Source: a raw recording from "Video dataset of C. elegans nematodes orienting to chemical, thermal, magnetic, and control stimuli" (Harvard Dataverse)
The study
The authors film groups of C. elegans in chemical, thermal, magnetic and control conditions to compare their migration behaviour.

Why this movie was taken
It is one of many assays, a control for the magnetic ones. The coils carry the current used for a 0.65 gauss field, but antiparallel, so they make no net field, only any heat or electrical disturbance. Nominally 20-30 wild-type (N2) day-1 adults are placed in a droplet at the centre of a 10 cm agar square; they can crawl away only once it is absorbed, at an unrecorded time. Single low-magnification greyscale USB microscope view, no fluorescent marker; worms are small bright curves that merge when clumped and may leave or re-enter the view. About the central 36 mm is seen, roughly 56 µm/pixel (inferred). 360 frames, 5 s apart, about 30 min (inferred; no timestamps). Undulations are not resolved. Blurred-copy subtraction leaves dark halos around clumps; static background, including worms that stay put, is dimmed. Fixed dark dots or crosses are taken to be plate features, reflections or pen marks of unknown meaning. Assays were randomly rotated.

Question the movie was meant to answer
How do worms move and distribute over time from the release point when the coils carry current but generate no net magnetic field?

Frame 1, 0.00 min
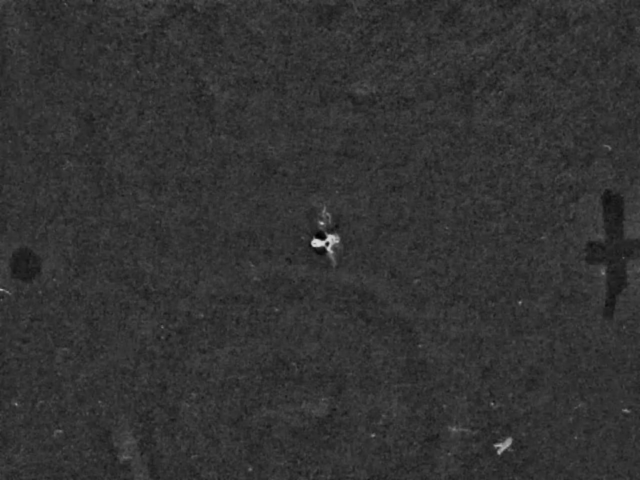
The system is a group of day-1 adult *C. elegans*, each about 1 mm long, released together on agar. A worm crawls by passing dorsoventral bends along its body-wall muscle under motor-neuron control, while sensory neurons bias how often it reverses and turns. In other work, worms taken off food first search locally with frequent reversals and sharp turns, then make longer runs over tens of minutes. AFD neurons sense temperature and have also been proposed, with dispute, to sense magnetic fields. Here the antiparallel coil currents cancel the field, so any shared heading would have to come from heat, electrical disturbance, another plate cue or chance.

At the start, most of the visible worms are still gathered at the release point. Their bodies merge into a branched clump roughly 1.5 mm across, so they cannot be counted. Thin curved forms beside it and a faint strand on the opposite side are probably individual worms at the edge of the group, perhaps starting to leave. One still frame cannot show whether the droplet still holds them by surface tension or has already soaked in. The forked object far from the clump could be early leavers or debris; movement will decide. No directional dispersal is established yet.

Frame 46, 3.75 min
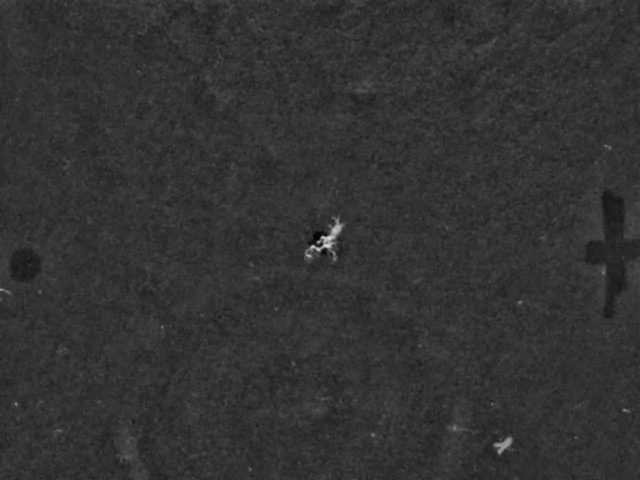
The worms are active but have not dispersed: over nearly four minutes the group keeps rearranging around the release point, and the one worm that gets clear comes straight back. It detaches at about 1.2 min, crawls to nearly 3 mm from the release point by 1.42 min, turns, and is back beside the group by 1.6 min, so muscle and traction already suffice for a short run. Elsewhere body-sized curves project from the clump and are replaced by others, as the animals bend and shift against one another. The aggregate is mostly compact at first, then opens after about 2.5 min into a looser, elongated network about 3.5 mm from tip to tip.

Free crawling, typically 0.1-0.2 mm/s in other work, would carry a worm over 20 mm in this time, so something holds most of them back. Residual liquid pulling bodies together by surface tension is a likely cause, though the early escape and return shows that turning also keeps worms near. The loosening may mean the liquid is soaking in, though the droplet's edge is not visible.

The outlying strands noted at the start did not become departures, and the forked object has not moved, so it is probably debris or an inactive worm. The elongation alone gives no evidence of a shared heading.

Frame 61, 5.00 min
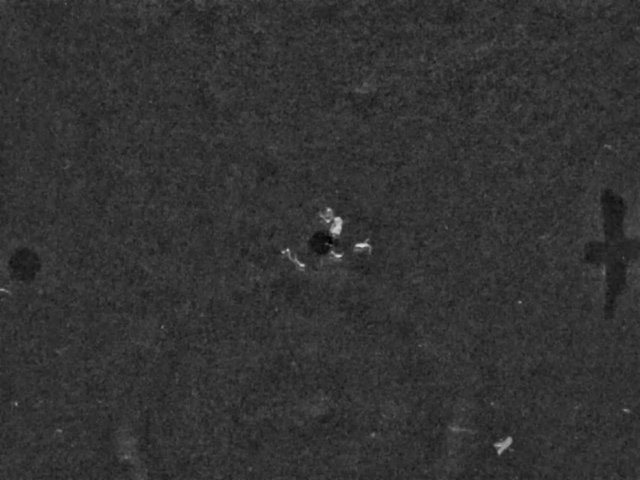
The worms are now breaking out of the aggregate, so whatever held them together has weakened. Their network first draws in to a shorter mass, then splits after about 4.2 min into separate groups around the release point. By 5 min, slender body-sized forms lie about 2 mm out on opposite sides with open agar behind them. The longer strand exceeds one adult's length, so it is probably two worms touching.

These animals move roughly 0.03-0.1 mm/s, allowing for uncertain identities. That fits slow, turning crawling, and one path skirts the release point instead of running straight outward. Capillary pull probably fell as the droplet soaked in, letting the bends of the body grip the agar and produce thrust; gradual untangling could also contribute.

A compact, changing clump remains, so release is staggered. Departures on several sides give no sign of a shared heading, though they are too few to exclude a weak bias. The distant forked object still has not moved.

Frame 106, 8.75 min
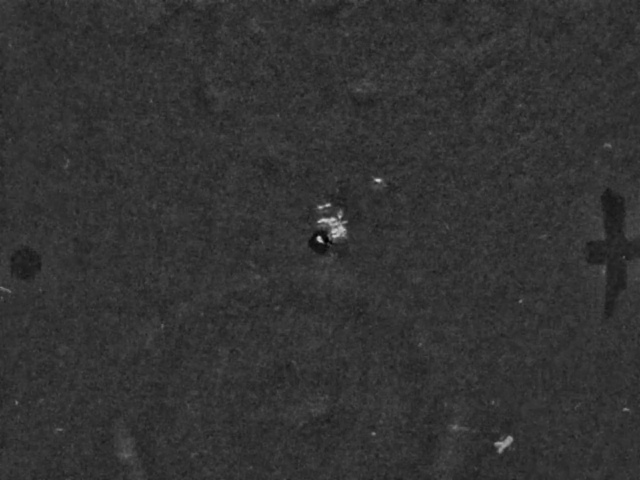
The 5-minute breakout was temporary: the outlying worms turn back and rejoin the group, which then begins to open again. The worm on one side is back beside the release point by 5.7 min. The pair opposite lingers about 2 mm out, then crawls in and merges between about 5.8 and 6.3 min, at roughly 0.05 mm/s. Another short excursion at 6.6 min also ends in return.

The mass is tightest near 7.5 min, then loosens into several body-sized strands. One worm gets clear within about 15 s of 8.75 min, and by then lies about 4 mm from the release point, crawling at roughly 0.1-0.2 mm/s, ordinary free-crawling speed.

My earlier inference that capillary hold had largely failed was premature for most of the group. A remaining liquid film may still draw bodies together or turn worms back at its edge; reversals during local search could do the same. One departure says nothing about a shared heading.

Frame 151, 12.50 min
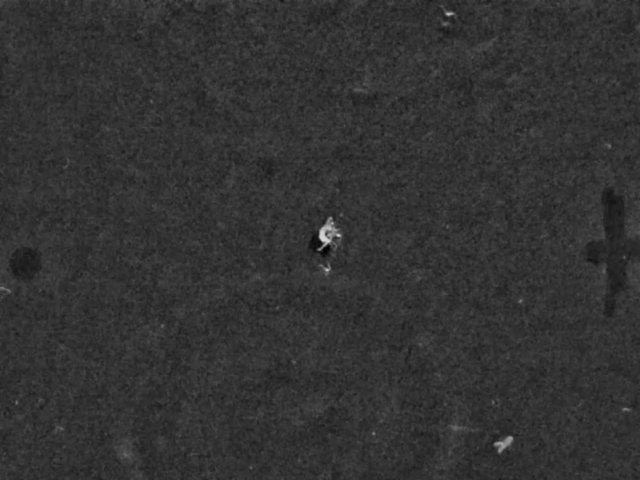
One worm now makes a true departure while the rest of the group stays held. The worm seen about 4 mm out at 8.75 min runs almost steadily outward at roughly 0.27 mm/s and reaches the edge of the view, some 18 mm from the release point, by about 9.7 min. Its long, fairly straight run shows that the agar already gives full traction and that the current has not stopped locomotion, so the restraint acts on the worms still at the release point.

There, other worms emerge on different sides, reaching about 3 mm out by 11.25 min, but crawl back within 10-20 s. The group draws into a compact mass by 11.83 min before strands project again and one bent form lies just outside. This repeated loosening and tightening fits a lingering liquid film pulling bodies together, with reversals during local search probably adding to it.

A worm appears at the edge of the view by 11.83 min, about 5.5 mm along from where the departing worm left, and shifts back and forth there. It is probably the same animal returning after about two minutes out of sight, though another worm is possible. One departure shows no common heading.

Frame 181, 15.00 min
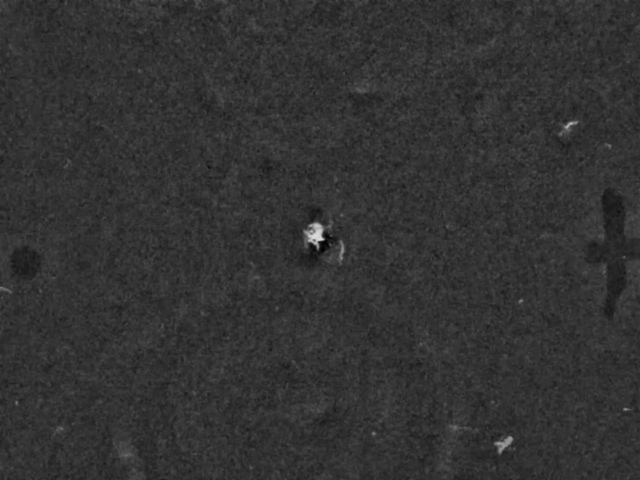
The contrast between a free worm and the held group is now clear, which points to a restraint local to the release point. The worm at the edge of the view, probably the one that left earlier, crawls in and covers about 25 mm of winding path in 2.5 min, averaging close to 0.2 mm/s with near-stops and bursts above 0.3 mm/s. So the agar supports normal traction and the current has not stopped locomotion there. Its sharp changes of direction leave it 14-19 mm from the group throughout, suggesting turns or reversals and no held heading.

Near the group, worms keep emerging on different sides to about 3 mm and returning. One curves around the release point and rejoins within about 25 s. Another lingers about 3 mm out between 14.17 and 14.58 min, then crawls back, rounds the near side of the group and merges by about 14.9 min, while a different body stretches out only 1.5 mm from the release point. Because the returning worms crawl in along curved paths, turning during local search explains their return at least as well as liquid pulling them back; liquid may still hold them once they touch the group. Net dispersal of the group is limited to the one earlier departure.

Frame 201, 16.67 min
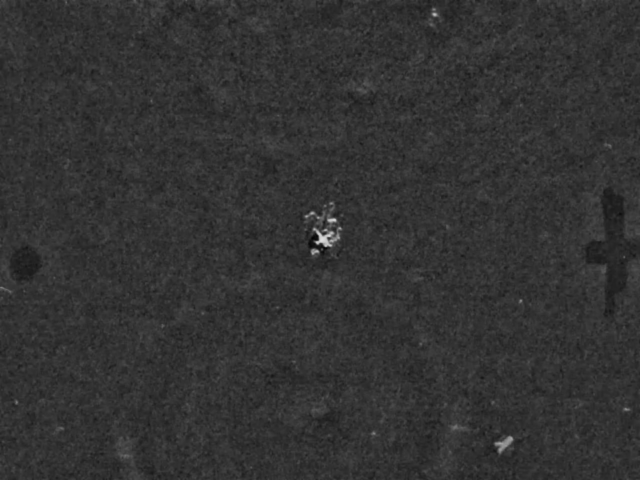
The group is still cycling between extension and return, now with more worms moving apart at once. The worm-length strand seen at 15 min bends and merges back into an arm of the group by 15.59 min. Body-sized forms then project on opposite sides, and one about 2 mm out is gone within 20 s. By 16.42 min bodies line a partial ring around open agar, and 15 s later they spread into a lacy network about 3 mm long. Worms following or pinned at the edge of a shrinking liquid film could make this ring, but so could bent, touching bodies. The opening may be another temporary loosening, as earlier ones were.

The free worm keeps crawling at about 0.2 mm/s on average, but for much of this interval it shuttles back and forth over a few millimetres, alternating near-stops with moves of up to 0.3 mm/s. In the last 20 s it makes a sustained run at roughly 0.2-0.3 mm/s toward the edge of the view. That pattern suggests repeated reversals and turns followed by a run. It stays 13-16 mm from the group, so its path shows no consistent attraction to it and no fixed heading.

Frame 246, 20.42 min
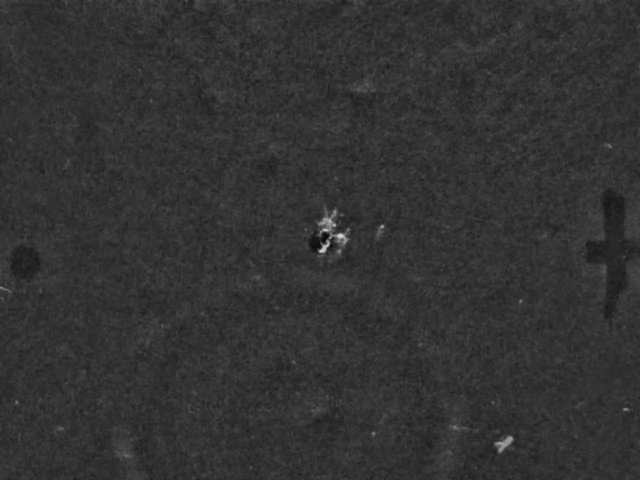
The group's loosening at 16.67 min was again temporary: within 40 s the worms were drawn back into a mass about 2 mm across. Arms of joined bodies then extend on several sides, and by 18.50 min separate forms lie just beyond them. A strand about 2 mm out at 19.17 min is gone 40 s later, probably reabsorbed, as the bodies link into a loop. By 20.42 min the group has loosened into unequal clusters. One worm-sized form lies about 3 mm from the release point, having emerged about 30 s earlier and moved at roughly 0.05 mm/s; most earlier excursions reached as far and did not last.

The worms are still active, so loss of movement does not explain why nearly all remain. Residual liquid bridging their bodies remains likeliest, with local turning contributing. A loop reappearing after collapse weakens my idea of a single shrinking film edge; touching, bending bodies fit better, though subtraction darkens the loop's centre.

The free worm runs out of view within seconds of 16.67 min, leaving no worm visible away from the group for the next few minutes. No shared heading is evident.

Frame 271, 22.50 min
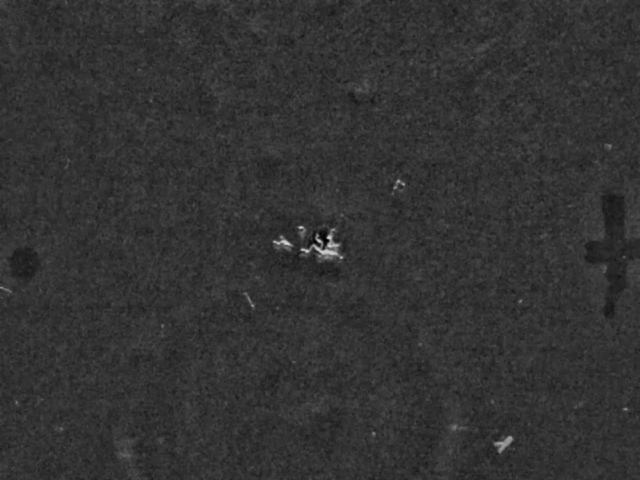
Two worms now get well clear of the group in opposite directions, but neither holds an outward course. The worm that lay 3 mm out at 20.42 min runs at roughly 0.13 mm/s to about 6.5 mm from the release point by 21.09 min. It then moves partly back, out and back again, and nearly stops by 22.17 min, with its body compactly bent about 5 mm out. A second form, 2.6 mm out on the opposite side at 20.75 min, crawls back into the group within about 20 s. Near 21.6 min another worm emerges on that side and reaches nearly 6 mm by 22.17 min before slowing and changing direction.

The first worm turns back well beyond the excursions I attributed to a film, so local-search turning, a neural decision, probably contributes more than I had credited. The core still opens, tightens and reopens, with strands projecting about 2 mm, so residual liquid may still hold the rest. Two worms on opposite sides show no shared heading.

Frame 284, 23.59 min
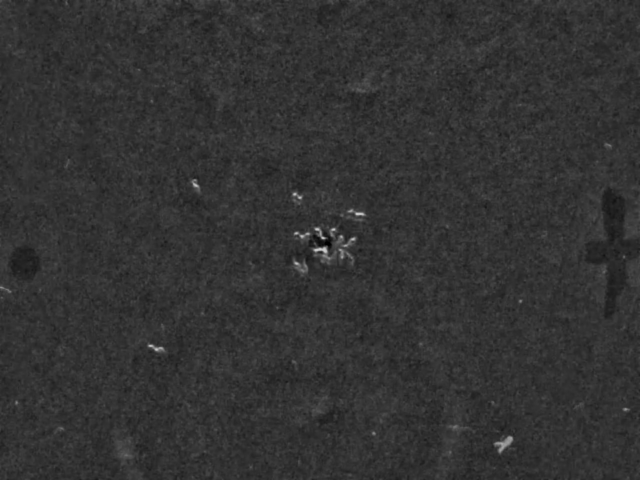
The group now opens wider than at any earlier time, with worms getting clear of the release point at running speed while the core loosens behind them. From about 22.67 min, one worm crawls out at roughly 0.1-0.2 mm/s and is about 11 mm away by 23.59 min. A second, probably one animal from 23.00 min, runs at about 0.2-0.27 mm/s and reaches 8 mm. Both leave on the same side, then turn apart, so they show no shared heading.

The two worms that had got 5-6.5 mm out did not keep going: both headed back to within about 2-3.5 mm of the core. Since they turned on open agar, reversal and turning during local search explain this better than liquid.

By 23.59 min the core has opened into many separate, radiating bodies. Capillary bridges between worms have probably weakened as liquid soaked in, letting more of them push off the agar, though earlier openings closed again.

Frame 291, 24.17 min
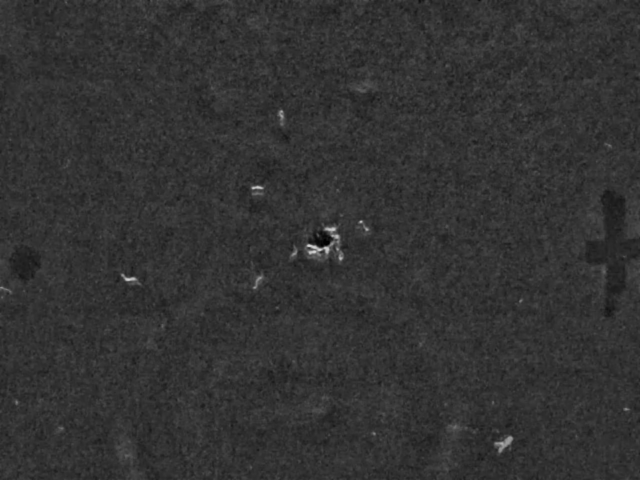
The group is now dividing into a few worms that stay free and a core that re-forms. The radiating bodies at 23.59 min draw back within about 25 s into an uneven ring roughly 2 mm across, so the wide opening was brief. Dimming of bodies that stay still may exaggerate its open centre. Two of three worms strung out on one side at 23.84 min are gone 10 s later, probably reabsorbed; the third keeps going outward.

The two leading worms do stay out. One runs at about 0.18 mm/s and the other at about 0.12 mm/s, yet both curve around the group, remaining roughly 6.5-8 and 11 mm from it. Fast crawling therefore adds almost no outward distance. A gentle steering bias or chance could bend such paths.

The third of the strung-out worms and one more reach 4-5 mm at about 0.13 mm/s, the former then nearly stopping. Continuing return fits residual liquid holding the core, with search turning contributing farther out. Most free worms lie on one side, but their headings differ, so a shared heading is still not established.

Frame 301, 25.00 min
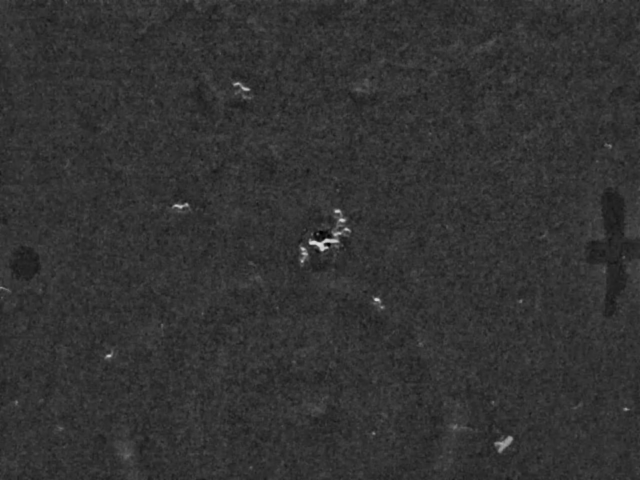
The group is slowly losing worms to the surrounding agar, while others still return. The two leading worms, which had been circling the group, now gain distance: over 50 s they move from about 7.5 to 10 mm and from 11 to 13.5 mm out. One does so in bursts, with a run, roughly 15 s of little net travel, then another run, as expected from runs broken by reversals or turns. A third, if tracked correctly, sustains about 0.25 mm/s but loops from 4 mm out to 11 mm and back to 8 mm.

The worm that had nearly stopped 4.7 mm out returns and merges with the core by 24.84 min. Its turn began on open agar, so search behaviour or possibly attraction explains its return better than liquid, which may still hold it once it touches the group.

Another worm emerges on the opposite side, reaching about 4.6 mm at roughly 0.15 mm/s. This further weakens any one-sided bias. The core opens, then tightens, leaving sinuous bodies along its flanks.

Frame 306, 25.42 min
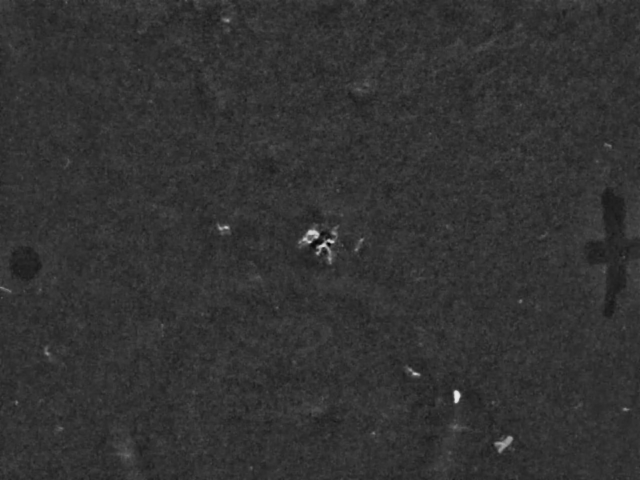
Individual worms now gain real distance while the core still holds the rest. Over 25 s the two leading worms move from about 10 to 13.5 mm and from 13.5 to 16.5 mm out, and the worm on the opposite side doubles its distance from 4.6 to 9 mm. All three travel at roughly 0.14-0.18 mm/s in widely different directions, so sustained runs are carrying them outward without a shared heading.

The fourth free worm runs toward the group at about 0.25 mm/s, contracts into a compact bend about 4.7 mm out, then doubles back. A deep-bend turn probably reoriented it. Turning away on open agar fits search behaviour better than the attraction to the group I suggested earlier.

The core's projecting arms draw in within about 10 s, then bodies splay out again, while another worm lingers 2-3 mm away, fitting residual liquid. A bright, motionless spot that appears within 5 s is probably not a worm.

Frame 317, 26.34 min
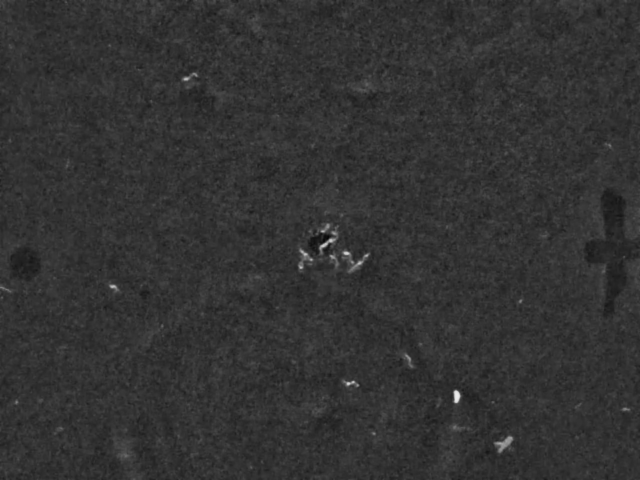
Worms keep leaking from the group, but their outward progress is broken by turning. The worm lingering 2-3 mm away probably skirts the group and then runs out at about 0.2 mm/s, reaching 8 mm by 26.34 min. If so, liquid was not holding it, as I suggested.

The worm that had doubled back coils into a compact loop at 25.75 min, changes heading, then speeds up to about 0.25 mm/s, ending nearly 12 mm out. A deep-bend turn followed by a run fits local search.

My view that sustained runs were carrying three worms outward lasted only briefly. One briefly moves inward, then reaches the edge and probably leaves view by 26.00 min. Another turns back from 16.5 to 12 mm, and the third comes in from 9 to about 6.5 mm before heading out again to 8 mm. Their headings still diverge.

The core loosens into separate strands up to 2.6 mm out, suggesting weaker binding between bodies, though earlier openings reclosed.

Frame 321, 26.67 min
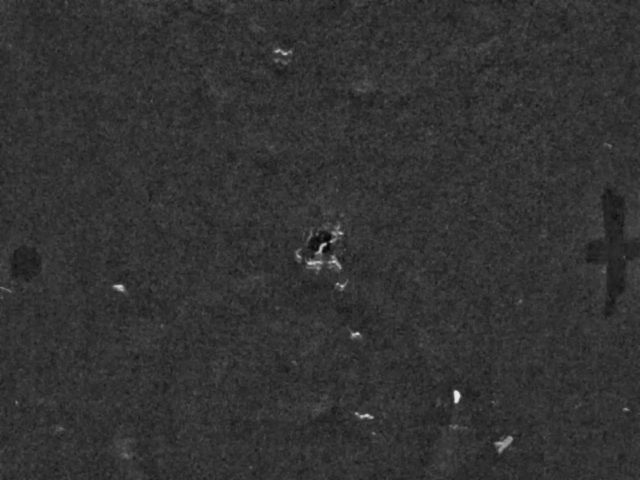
The worms outside the group are crawling vigorously, but their steering turns much of that speed into circling or return. One keeps up about 0.28 mm/s for 20 s, yet it curves around the release point and ends slightly closer, at about 11 mm instead of 12 mm. Of two worms both about 8 mm out, one curves outward to nearly 10 mm at 0.2-0.27 mm/s. The other turns back within about 5 s, runs inward, then slows to about 0.07 mm/s some 5.4 mm out. A further worm shifts back and forth by less than a body length, probably during brief reversals. Such differences at the same moment fit independent local search better than a shared cue.

The core's loosening at 26.34 min again reverses: by 26.50 min most strands draw into a ring, then bodies line one flank. At least one worm skirts the core about 2.5 mm out without merging, so recapture is incomplete. Residual liquid probably still binds touching bodies, although body contact alone could keep them together.

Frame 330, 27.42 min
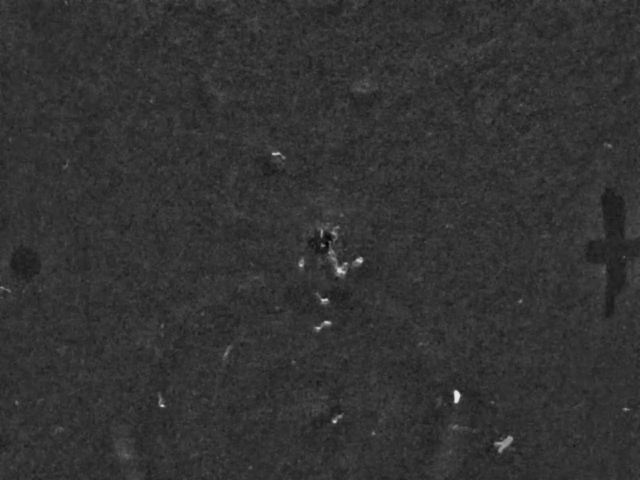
The group is losing its hold on its members, but free worms still turn about as often as they get away. Two worms on the same side trade places. If the tracks hold through a close pass, the one that had slowed 5.4 mm out resumes and reaches about 10 mm, while the other loops in from 10 to 4.7 mm at up to roughly 0.29 mm/s. Opposite them, a worm runs inward at about 0.25 mm/s, then veers sideways some 5 mm short of the group. Turning on open agar favours search steering over liquid or steady attraction.

The nearby worm I thought was being partly recaptured probably leaves instead, reaching 8 mm at about 0.17 mm/s. The farthest dips from nearly 12 mm to about 11 mm, then reaches 12.5 mm, mostly circling.

Several bodies detach, skirt the core and sometimes rejoin, and by 27.42 min bright bodies collect on one flank. Bridging liquid has probably weakened. More worms lie on one side, but their opposed headings argue against a shared direction.

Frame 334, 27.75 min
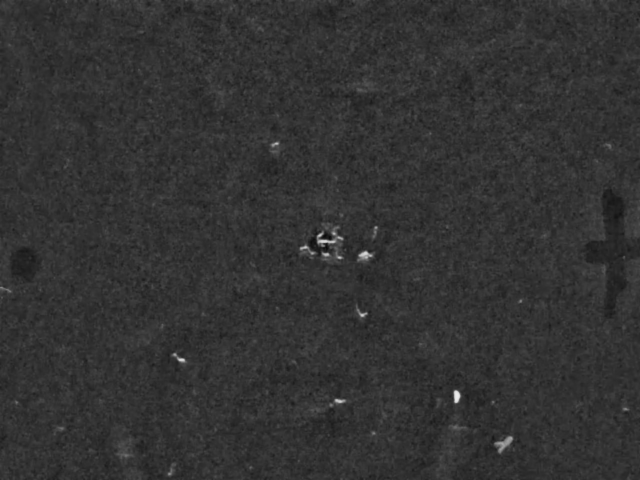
The group is shedding worms from its flank, and those outside still either run outward or turn back. The bodies bunched on one flank separate from the core within 5 s as a strand too long for one adult. By 27.75 min it has split into two parts 2.5-3 mm from the release point. Touching bodies therefore stay together briefly even away from the core, which fits liquid films or contact between worms, though they could simply be crawling side by side.

Of the two nearby worms, one probably runs back into the core at up to 0.27 mm/s; the other approaches to about 3 mm, then veers out to 4.5 mm. Turning away that close weakens the case for steady attraction to the group. Two farther worms gain distance, one from 8 to 10 mm after a near-pause, the other from 12.7 to 15.4 mm. Two others make no lasting outward progress: one shifts out and back near 6 mm, while another moves inward to about 9 mm and almost stops.

In the core, a straight body about one adult long barely moves for 10 s while its neighbours rearrange, so some worms may be pausing or pinned. Headings remain mixed.

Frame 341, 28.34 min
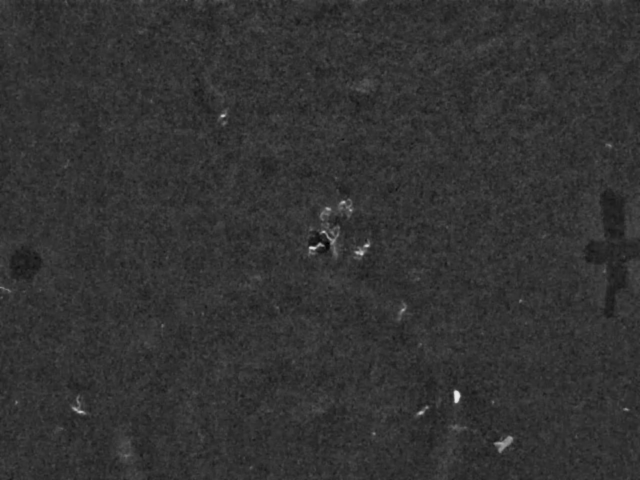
The group is unravelling again while the free worms settle into longer runs. Core bodies extend on one flank from about 28.00 min, and by 28.34 min looped strands lie about 2 mm from the release point with few bodies behind them. The straight body I suggested might be pinned has bent or been displaced within 5 s, so lasting immobilisation is unlikely. The two nearby clusters close up side by side instead of leaving, which contact or residual liquid could explain.

One free worm runs inward at about 0.3 mm/s, veers about 4.8 mm from the core and runs out to 9 mm without an evident pause. That looks like curved steering more than a stop-and-turn reversal. The worm that had almost stopped shifts briefly, then runs at about 0.23 mm/s to 11 mm.

Two others converge about 17 mm out and touch by 28.34 min. Chance crossing or attraction could explain this; their different headings before meeting argue against a shared direction.

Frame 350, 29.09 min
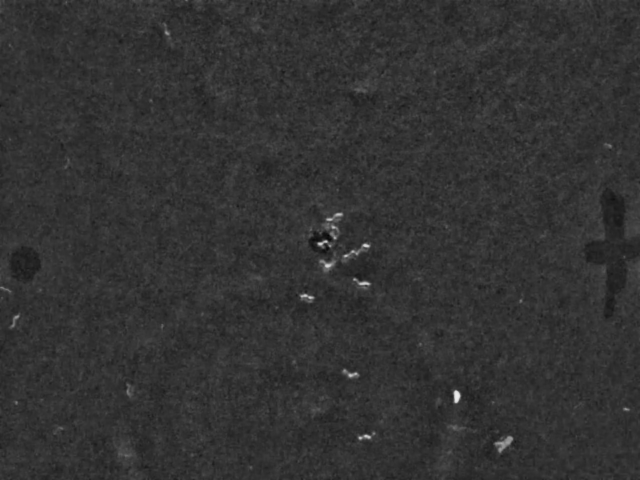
The group is separating into individual worms, but leaving it still does not mean heading straight outward. The flank clusters that had closed up resolve into body-sized forms by 28.67 min, so whatever joined them, liquid or contact, no longer holds them firmly. Two of these worms then curve around the core, one 3-4 mm out at roughly 0.14-0.2 mm/s and the other about 3.3 mm out. A third, about 1.5 mm out on another side, probably merges back. By 29.09 min a strand of about 1.6 mm is probably two worms in line.

Farther out, the touching pair separates within 10 s. One worm reaches the edge of the view and follows it; the other curves inward. My attraction suggestion therefore weakens: a chance crossing fits better, and in other work N2 worms show little aggregation. Two more nearly meet, then diverge, so their identities are uncertain. Another runs from about 9 to 14.5 mm at 0.13-0.26 mm/s. Headings remain mixed.

